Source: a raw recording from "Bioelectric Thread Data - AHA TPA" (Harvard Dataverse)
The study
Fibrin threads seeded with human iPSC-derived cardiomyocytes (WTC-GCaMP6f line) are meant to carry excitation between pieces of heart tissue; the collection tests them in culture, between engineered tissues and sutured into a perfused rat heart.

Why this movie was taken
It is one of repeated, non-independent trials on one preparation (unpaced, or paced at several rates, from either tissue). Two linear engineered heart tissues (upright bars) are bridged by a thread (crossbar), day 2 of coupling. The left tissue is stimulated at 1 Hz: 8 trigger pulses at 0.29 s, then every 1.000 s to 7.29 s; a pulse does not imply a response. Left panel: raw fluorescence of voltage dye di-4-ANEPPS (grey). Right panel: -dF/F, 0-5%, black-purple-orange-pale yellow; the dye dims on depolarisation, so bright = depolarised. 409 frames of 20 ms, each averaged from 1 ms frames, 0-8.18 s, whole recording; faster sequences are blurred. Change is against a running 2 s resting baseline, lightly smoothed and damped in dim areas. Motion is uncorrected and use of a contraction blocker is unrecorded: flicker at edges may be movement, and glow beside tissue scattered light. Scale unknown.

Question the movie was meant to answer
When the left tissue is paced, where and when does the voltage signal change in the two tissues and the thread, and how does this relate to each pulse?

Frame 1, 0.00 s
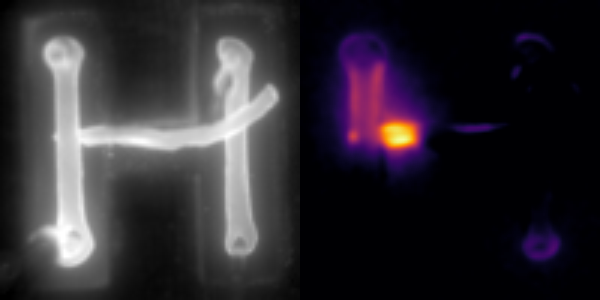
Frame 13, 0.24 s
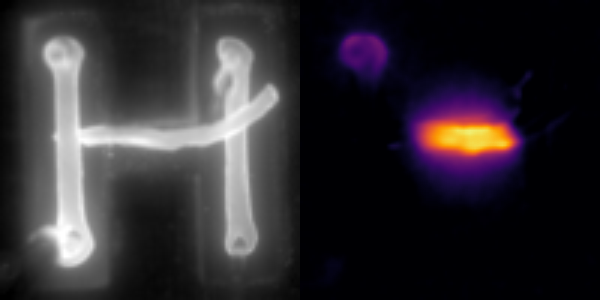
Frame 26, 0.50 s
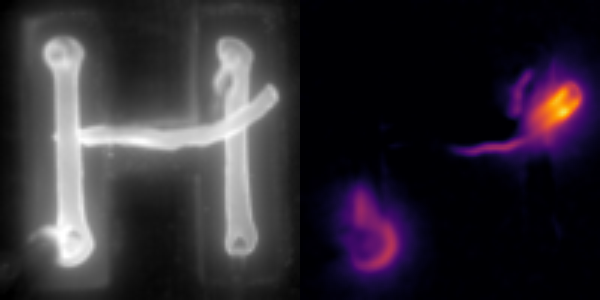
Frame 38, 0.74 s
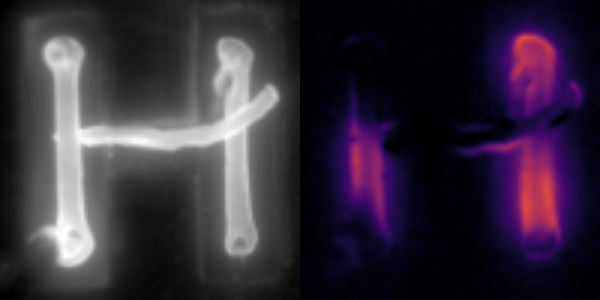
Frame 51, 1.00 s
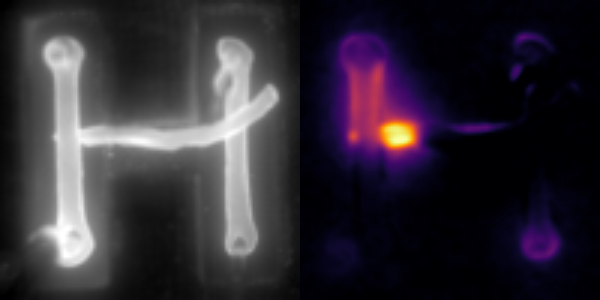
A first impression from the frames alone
The thread is entered only near the end of the shaft's depolarised phase, so entry may be close to failing. Seen: the shaft level with the thread is depolarised by about 0.74-0.75 s, but the thread's first cells light only at about 0.92 s, and the shaft beside them is recovering by about 1.0-1.1 s. The same timing recurs near 2, 3, 4, 5, 6, 7 and 8 s. The 0.15-0.2 s wait therefore uses most of the 0.2-0.3 s for which each stretch of shaft stays depolarised. Inference: the thread may be charged slowly through the shaft's plateau and reach threshold shortly before that current ends. If so, shaft action potential duration, rather than thread refractoriness alone, would decide whether a beat enters. That would fit the entry failures reported for the faster trial, although that trial was paced from the other tissue. Known from cardiac work: with weak coupling, calcium current during the plateau can support conduction with very long delays. A delay this close to the action potential duration also brings the junction near the conditions for a returning echo beat. No echo is seen here.

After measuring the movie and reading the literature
Heartbeat signal enters the thread late
At one beat per second the signal appears in the thread about 0.2 seconds after reaching the neighbouring tissue, over three quarters of the time that tissue stays excited, and in this one preparation the wait was shorter when beats were further apart.

The test that would decide the mechanism, changing shaft duration and recording at 1 ms, cannot be run here. What follows is timing in one preparation.

On 24 of 24 beats at 1 Hz, in three trials, the thread becomes visibly excited 0.21-0.23 s after the shaft reaches its level, at 0.79-0.89 of the shaft's half-height duration. A thread stub on the far side of the shaft fires together with the visible thread, so the signal spreads from a hidden point. Tracing back on 21 beats puts entry at 0.54-0.63 of the duration: late, but not at the end. Coarser time binning gives the same wait. Arrival under the thread is interpolated, so absolute delays are less certain than their changes.

The wait changes with rest. At 0.5 Hz it is 0.14 s on 4 of 4 beats. Unpaced, two closely coupled beats take about 0.12 s longer from shaft to thread than three isolated ones. At 1.5 Hz from the other tissue, delay grows and then entry fails in 2 of 2 sequences, recovering after the pause. This is Wenckebach behaviour. Shaft duration is nearly flat, 0.234-0.243 s, and does not track delay; thread rest does. But at a fixed rate a long delay itself shortens the next rest, so that correlation is partly built in, and an unvarying duration is not a test of duration. Between rates, conduction speeds, and at 0.5 Hz shaft duration, changed as well.

The reader's inference is therefore partly supported. The delay is long and depends on rate, and the companion junction fails at 1.5 Hz; no beat failed at 1 Hz. Shaft duration may be a ceiling, since the last conducted delays were 0.83 and 0.99 of it, but a minimum rest of about 0.28-0.30 s fits the same two failures. Slow charging of the thread is unresolved: the foot mostly matches scattered light, yet close to the shaft it exceeds the control at 1 Hz and on both failed beats.

The record reports only successful propagation, and no source paper was found. The nearest opened work is the rabbit atrium-to-AV-node step delay that grows and fails (PMC10154624); delay before block at weak coupling is also established (PMC12740972, PMC4201087). What is new is only the case: an engineered thread junction, with its delay set against the tissue's own duration.

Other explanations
1. Shaft duration as deadline (reader's idea, restated): entry fails when the recovery-set delay reaches source APD. For: last conducted delays were 0.83 and 0.99 of APD50 in 2 of 2 sequences. Against: APD did not track delay (+0.03, n=9; at 1 Hz +0.38, p=0.09, n=21), and its range was small; absolute delays rest on extrapolated arrival. About 0.3 as an added constraint.
2. Plain minimum rest interval. For: 2 of 2 failures at rests of 0.284 and 0.248 s, all 8 conducted beats with measured rest at 0.303 s or longer. Fits as well as 1. About 0.5. Compatible with the best reading.
3. Slow conduction through hidden tissue, shaft depth or hidden thread, rather than one step. The stub and x31 firing together argues against the thread part only. About 0.2.
4. Motion, scatter or processing. Upstrokes of 4-6% dF/F with sd about 10 ms and re-binning argue against. Below 0.05.
5. Slow charging of the thread through the plateau (reader). Mixed: far foot matches scatter, but x28 at 1 Hz exceeds control, and in 2 of 2 failed 056 beats the near foot exceeds a control row (67, 59, 55 v 47, 41, 27 units; 87, 61, 60 v 39, 29, 29), matching it further out. This could be subthreshold spread or extra scatter at the junction; unresolved. Calcium current was not tested.

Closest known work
Nearest: PMC10154624 (opened): rabbit heart optical mapping; a step delay between atrium and AV node grows (26 to 89 ms) and then fails in Wenckebach cycles, while conduction beyond stays steady. Same: boundary delay that grows and fails. Differs: native node, shorter delays. Left as new: the case in an engineered human-cell thread, and the delay measured as a fraction of source duration there.
PMC12740972 (opened): review of ventricular cell pairs; raising junction resistance lengthens delay, then blocks; L-type calcium current in the leader supports transfer. Differs: delays of milliseconds.
PMC4201087 (opened): review; at structural mismatch calcium current carries excitation once local delay exceeds about 2 ms. Differs: no iPSC thread.
PMC12787915 (opened): cardiomyocytes on fibres newly placed on a monolayer show delayed and every-second-beat transmission. Differs: single cells, hours after contact.
PMC1233475 (Joyner 1996): tried, not in the open collection.

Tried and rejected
A fixed entry point higher up the shaft: the shaft front at inferred entry differs with rate (inference). First failed-beat foot test: invalid, baseline fell on the preceding thread beat; redone with a later baseline and ambiguous, so the earlier statement that scatter fully explains the foot is withdrawn. Raw half-rise times at thread level: two-step trace, replaced. First script failed on an import. Movies 034 and 042 not opened.

